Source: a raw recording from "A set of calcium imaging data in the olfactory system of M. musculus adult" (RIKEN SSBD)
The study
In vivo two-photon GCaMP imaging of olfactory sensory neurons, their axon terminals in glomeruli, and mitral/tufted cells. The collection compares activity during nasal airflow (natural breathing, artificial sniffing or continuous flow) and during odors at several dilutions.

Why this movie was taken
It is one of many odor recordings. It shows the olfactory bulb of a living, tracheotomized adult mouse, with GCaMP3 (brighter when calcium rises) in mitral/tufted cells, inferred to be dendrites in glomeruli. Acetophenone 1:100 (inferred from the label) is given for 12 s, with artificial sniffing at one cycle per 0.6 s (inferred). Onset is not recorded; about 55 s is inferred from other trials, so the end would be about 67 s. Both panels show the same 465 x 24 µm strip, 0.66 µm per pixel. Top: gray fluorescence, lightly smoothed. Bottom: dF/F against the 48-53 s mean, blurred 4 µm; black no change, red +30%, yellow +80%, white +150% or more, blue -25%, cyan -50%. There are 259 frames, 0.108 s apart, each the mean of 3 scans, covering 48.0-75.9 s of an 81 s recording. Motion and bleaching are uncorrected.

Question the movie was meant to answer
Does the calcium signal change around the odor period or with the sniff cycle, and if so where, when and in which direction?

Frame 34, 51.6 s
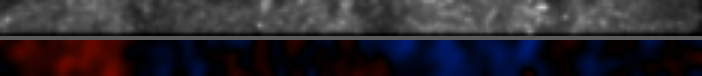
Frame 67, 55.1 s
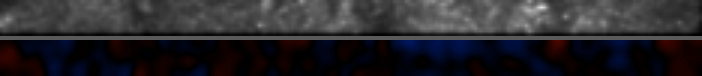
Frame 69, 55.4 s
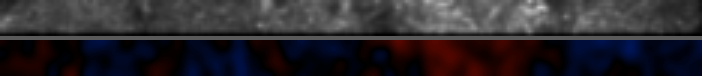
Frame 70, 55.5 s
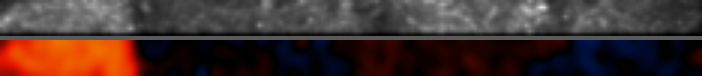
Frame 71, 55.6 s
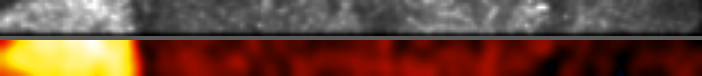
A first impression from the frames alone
Two sniff phases: odor-driven pulses lag the airflow phase by about 0.25 s, and the 'antiphase' middle stretch falls on the airflow phase. Carrying the 0.6 s cycle through the peak times in the notes, airflow peaks beyond the gap (51.8 to 55.4 s and 71.6 to 74.5 s) share one phase. Odor-driven peaks of the end glomerulus (56.2, 56.9, 57.4, 58.1, 65.3, 66.5, 67.0 s) fall about 0.2-0.3 s later in the cycle. End-glomerulus troughs (59.0, 64.4, 65.0, 65.6 s), when the middle stretch is highest, fall near the airflow phase. The small ripple left in the suppressed glomerulus is also near the middle stretch's phase. The middle stretch may therefore carry an early mechanical or airflow component made visible by odor depolarization, rather than a slow odor input delayed by half a cycle. Mechanical drive preceding odor drive within a sniff would suit a phase code. Against this, the middle stretch shows no clear airflow rhythm before odor. Late odor input or inhibition and release would give the same phase.

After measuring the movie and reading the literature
Opposite sniff timings appear even in clean air
In one mouse field, imaged in four trials, two olfactory bulb glomeruli already pulse at nearly opposite moments of each artificial sniff in clean air, and a third region with the later timing also responds later to the first odor sniff, which argues against that timing being air drive that comes before odor drive.

Key limits first: one field, one odor, four repeat trials, and no sniff record, other sniff period or clean-air control. Only two of seven regions have a significant clean-air rhythm before odor.

Mitral/tufted glomerular signals in this strip pulse with every 0.6 s artificial sniff. The reader saw an airflow phase beyond the gap, an odor phase about 0.25 s later in the end glomerulus, and a middle stretch lying on the airflow phase, and suggested early mechanical drive made visible by odor.

The timing is real. In 4 of 4 trials, relative to the clean-air peak of the airflow-locked glomerulus, the odor-driven end sits at +283±4 ms and the middle at -39±9 ms. Averaging three scans, gamma, saturation and lateral motion do not explain it.

The mechanism is not supported. Half a cycle has no direction in a steady rhythm, but the first odor sniff does: the middle peaks 216-226 ms after the end in 4 of 4 trials, at its steady phase. And the end glomerulus already pulses in clean air, 2.85% at -230 ms, nearly opposite the airflow glomerulus, in 4 of 4 trials. Both phases therefore exist before odor. The simplest account is that phase belongs to the region.

Several results speak against extending that to every region. The middle has no detectable rhythm before odor. Its neighbouring part leans towards the end's phase before odor (p=0.058) yet takes the middle's phase in odor. The edge strip peaks late on the first sniff but is early in steady state (all). First-sniff half-rise does not separate the middle from the early-phase right region. I put region-specific phase at about 65%.

Part of the reader's idea survives. After odor, while still brighter than baseline, the middle pulses by 2.3% at the airflow phase in 4 of 4 trials. Unmasked airflow input or lingering odor-driven activity could do this. Inhibition by early regions could also shape the middle's phase during odor, and is untested.

The airflow glomerulus is 64-147 ms earlier in odor than in clean air against both baselines. The end shows this only against its pre-odor baseline, not its post-odor one, so I no longer claim a shared advance.

Sniff locking without odor, differing phases and glomerulus-specific latency are in print; PMC7378796 is the nearest I opened. The likely source paper has mechanosensory phase coding as its title and could not be read, so it may already contain all of this.

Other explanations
1. Early mechanical component unmasked by odor depolarization (first reader). For: the middle is near the airflow phase during odor; an airflow-phase rhythm appears in it after odor, while it is still 20-37% above baseline (4/4 trials). Against: the middle follows the end on the first odor sniff, 4/4; clean air already has both phases. About 15% for the during-odor pulses; about 50% for the post-odor rhythm alone.

2. Inhibition of the middle by early regions, with release. For: the middle waveform resembles an inverted end waveform and decays after the first sniff. Against: first response is excitation, with no clear dip; the rhythm outlasts the end's response. Not excluded as a sharpening of phase, or for phase changes such as in part B; about 20-25% as main cause.

3. Negative electronic or optical crosstalk from the end (ratio about -0.16). Against: at first end rise the main trial shows end +75% with middle unchanged (+0.4%; expected -12%); the other 3 trials are indecisive (end +21 to +24%, expected -3 to -4%, seen -1 to -3%). Post-odor middle rhythm (2.3%) exceeds the end's (0.6%). Reverse crosstalk, airflow glomerulus onto end, predicts a constant ratio, but end amplitude falls from 2.85% to 0.62% while the airflow glomerulus stays near 5.5-5.8%. About 4%.

4. Motion: lateral negligible in 2 of 2 trials tested; axial untested. About 3%.

5. Indicator kinetics and averaging. Simulated saturation with 3-scan means shifts phase by 0-45 ms, later: too small for 280 ms.

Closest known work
Nearest opened: PMC7378796 (passages). Same: sensory terminals and mitral/tufted cells lock to sniffing without odor, with differing preferred phases; phase advance with odor is cited there. Different: natural breathing, single cells; passages read do not compare air and odor phase in adjacent glomerular regions. Left as new: only the within-field demonstration that an odor-excited glomerulus and an airflow-locked one are already opposite in clean air (4/4 trials, one field).

PMC6597857 (passages): artificial inhalation; diverse mitral/tufted latencies, and suppression by clean air in some cells; 0.25 Hz in the passage read.

PMC8059884 (passages): glomerulus- and odor-specific latency, adapting and suppressive glutamate input; no clean-air phase comparison in passages read.

PMC12236928 (passages): early glomeruli suppress mitral/tufted cells of later ones; no airflow phase comparison in passages read.

Iwata et al. 2017: not opened, known only from citations; overlap cannot be judged and may be complete.

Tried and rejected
Rejected: reset at odor onset; lateral motion (2 trials); gamma display effect (2 trials); the end's clean-air rhythm as isolated bumps (1-8 outlier frames removed: -228 to -253 ms, 1.2-3.3%).
Withdrawn after re-checking: that end, middle and airflow glomerulus advance together in odor; the end does not against its post-odor baseline. Also withdrawn: that every region keeps its phase.
Found nothing: pre-odor rhythm in the middle (p=0.31), edge (0.31), right (0.098), spot (0.060), part B (0.058); the same test finds the airflow glomerulus and end (p=0.0002).
Corrected: a check's peak finder caught a pre-rise bump in the airflow glomerulus in two trials; a check resolves all four. A check returned nothing and was rerun as 21 and 22. The source paper could not be opened.

